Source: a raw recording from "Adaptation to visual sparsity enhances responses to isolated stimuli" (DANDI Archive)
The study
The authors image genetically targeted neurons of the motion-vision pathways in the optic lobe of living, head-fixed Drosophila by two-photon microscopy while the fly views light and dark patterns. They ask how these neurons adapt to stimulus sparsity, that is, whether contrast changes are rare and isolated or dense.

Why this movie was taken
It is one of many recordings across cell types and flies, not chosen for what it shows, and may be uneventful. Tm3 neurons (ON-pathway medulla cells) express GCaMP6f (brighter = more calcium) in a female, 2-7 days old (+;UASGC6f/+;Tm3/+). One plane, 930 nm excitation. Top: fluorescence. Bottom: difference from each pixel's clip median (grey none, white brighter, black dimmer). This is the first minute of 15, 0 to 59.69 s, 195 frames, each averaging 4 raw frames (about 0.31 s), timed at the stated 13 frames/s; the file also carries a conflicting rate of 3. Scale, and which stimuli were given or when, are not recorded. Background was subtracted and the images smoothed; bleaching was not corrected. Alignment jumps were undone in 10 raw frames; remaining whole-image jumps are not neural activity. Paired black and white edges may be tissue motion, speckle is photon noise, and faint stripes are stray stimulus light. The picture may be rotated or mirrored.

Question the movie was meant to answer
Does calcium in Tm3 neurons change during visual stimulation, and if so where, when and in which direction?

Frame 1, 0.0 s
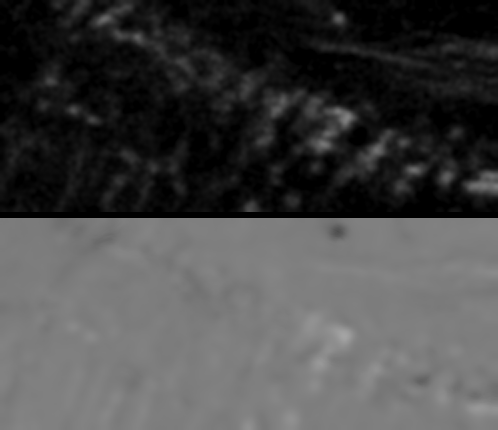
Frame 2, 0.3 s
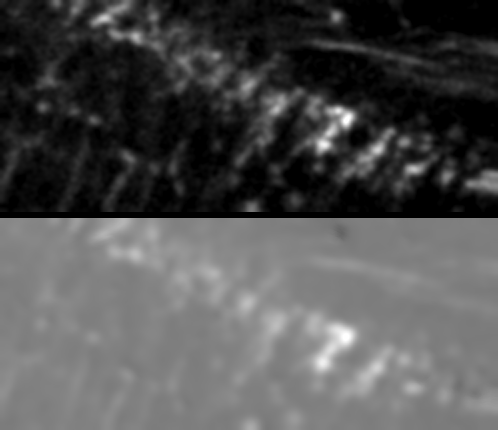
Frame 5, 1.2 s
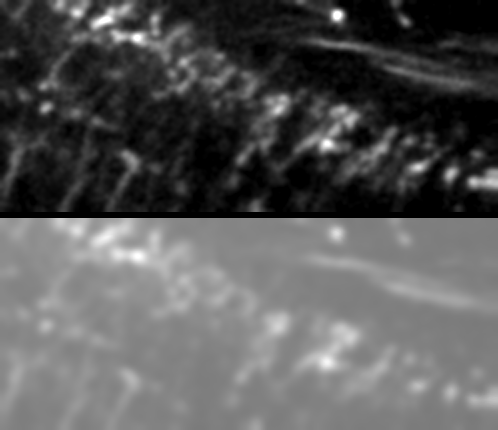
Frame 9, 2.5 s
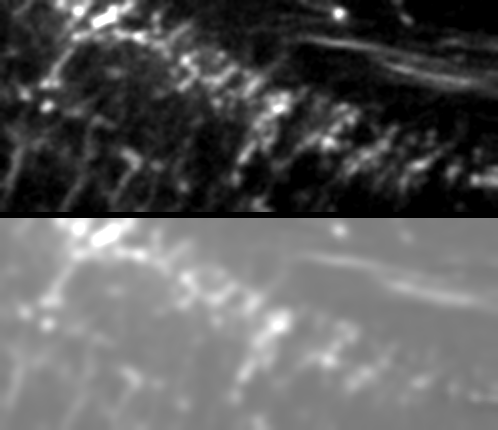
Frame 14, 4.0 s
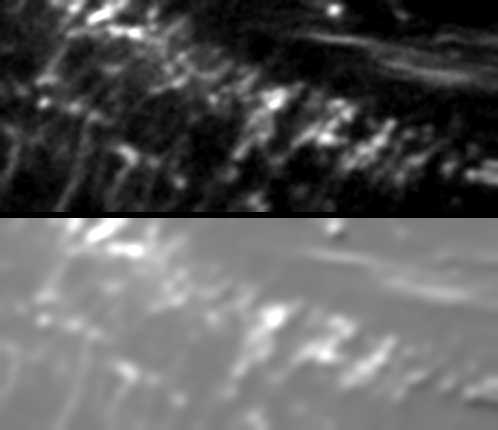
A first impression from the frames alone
A one-time calcium elevation at the start of recording recruits nearly every Tm3 process, lasts about 14 s and never returns on this scale. Fluorescence is low at 0.0 s, rises almost everywhere by 0.3 to 1.2 s, averages about four times the later level at 4.3 s and is back near its starting level by 14.8 s. Gains are unequal (some extreme-end boutons gain about a quarter while a fibre strand more than doubles), and the tissue pattern is kept in the first second, so laser power or focus explains it poorly. Bleaching does not explain the decline, because the signal began equally low. In other work Tm3 responses to light increments are transient, so a shared plateau of many seconds is unexpected for a single contrast step. Guesses: visual response to scanning or screen onset in a dark-adapted eye, two-photon excitation or heating effects, or arousal with octopaminergic modulation. My earlier comparison found no such rise in another Tm3 fly, so it is not an inevitable start-up effect.

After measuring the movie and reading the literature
Fly visual neurons surge as recording begins
In one fly, nearly all imaged Tm3 neuron processes brightened within a second of the recording starting, stayed bright for about 8 s and faded by 14 s; a recording of another cell type in another fly began with a similar rise that lasted under 3 s, but a second Tm3 fly showed none, so the cause is untested.

Tm3 cells are medulla neurons of the fly's ON pathway. In this recording 183 of 193 tiles of their processes brighten by more than half during the first 8 s, and in 191 of 193 no later stretch of that length in the minute is brighter. The first frame is at the later level; fluorescence doubles by frame 2, holds near 2.4-3-fold to about 8 s and is back by about 14 s. That is seen. Its cause is not tested: no logs, no dark control, no inert fluorophore, one fly.

The excerpt limits 'never returns' to one minute of fifteen. Averaging four raw frames cannot create a rise lasting many seconds. Background subtraction removes a single value per frame and cannot make unequal gains. Clipping only lowers the peak. Detector gain did not rise, as noise relative to brightness barely changes, and the rise is not a uniform scaling, though the margin is modest. The image is nearly still at onset. Against a stable plane, tile patterns before 30 s match those after only moderately, so exact gains are uncertain.

Two components were merged in the original description: the field-wide plateau, and a local mid-right step at 4.0-4.3 s that makes the fourfold peak. Strong flashes in both other first-minute movies begin at nearly that time. The step may thus be a first stimulus, but it leads theirs by a frame, the later train is barely followed (25 of 193 tiles, chance maximum 23), later events do not match, and tissue shifts then too.

The onset recurs in one of two other movies that begin at time zero. In Mi1 732, 109 of 110 tiles rise above 1.5 times their quiet level by frame 3, with a similar course, and none remains so by frame 9. In Tm3 725, only 3 of 131 rise. The same cell type in another fly thus lacks it, and no other movie keeps it for ten seconds. A response to the session starting (laser, scattered light, heat or screen) is my leading account, about 60%. Arousal or a different stimulus remain open. The decay, about 3.5 s against 0.7-0.9 s for flashes in other flies, suggests something slower than the indicator, but what is unknown.

The source paper was not accessible and the record is silent. The nearest paper opened, PMC11133737, delays scan onset in optogenetic experiments; no plateau like this was found. What is left as new is one movie's odd duration. It is mainly a caution about baselines taken from the first 15 s.

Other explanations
1) Arousal or movement with neuromodulation: could explain duration and differences between flies. Frame-to-frame image motion is not greater in frames 1-13 (0.81) than in 21-100 (0.84-0.92), though it exceeds frames 101-194 (0.59), and the large tissue shift follows the rise by 3-4 s. No behaviour record. About 18% as sole cause; more for the long tail. 
2) A different visual stimulus starting at 0 s in this file: file length differs and later events do not match; no log. About 15%. 
3) Laser, detector, shutter or focus transient: non-uniform rise and steady noise ratio argue against laser and detector gain; slow plane change is present but frame 1 and frames 100-140 share pattern (0.84) and level, so focus alone would have to leave and return while nearly all processes brightened. About 6%. 
4) Bleaching: frame 1 is at 0.95 of the later level. Under 1%. 
5) Slow indicator clearance after one event: flash responses in other flies decay at 0.7-0.9 s, but saturating calcium in this fly was not tested. Low.

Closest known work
Nearest opened: PMC11133737 (passages read), a Drosophila two-photon study of Dm9/R7/R8. Recordings are separated by at least 40 s darkness for dark adaptation, and in GtACR1 experiments scanning starts 2 s after the stimulus so that activity before it is unperturbed. Same: treats the start of scanning as something that can perturb activity. Different: optogenetic context, other cells, no seconds-long rise in the passages read. Left as new: one Tm3 movie with a roughly 10 s plateau at the start. PMC8711009 (abstract only, not opened): dark-adapted human pupils and two-photon vision of pulsed infrared; shows that pulsed infrared can be seen, different species and wavelength. PMC7515906 (passages read): Drosophila medulla imaging with baseline from 5 dark frames; no start-up response in passages read. PMC9651947 (passages read): walking suppresses small-object visual glomeruli; state-dependent gain, different cells and opposite sign. PMC8371135 (passages read): Tm3 as a T4 input; no start-up response in passages read.

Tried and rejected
1) A continuing shared flash train in the mid-right band, suggested by eye: not accepted. Group correlations are near their nulls; per-tile count marginally above all shifts (25 against 23); the positive control Mi1 732 gives median 0.92. 
2) 0.5 Hz power in tile traces: no distinct peak. 
3) Noise-ratio test for detector gain: negative; no case with a known gain change was available as a positive control, and it cannot test laser power. 
4) Uniform scaling: rejected by the frame 1 to 3-6 spread, 0.43 against late maximum 0.38; the margin is modest. 
5) Image motion as cause of the onset: not supported. 
6) The conflicting 3 Hz rate: flashes in the other movies repeat every 2.0 s at 13 Hz, a round number favouring 13 Hz (inference).

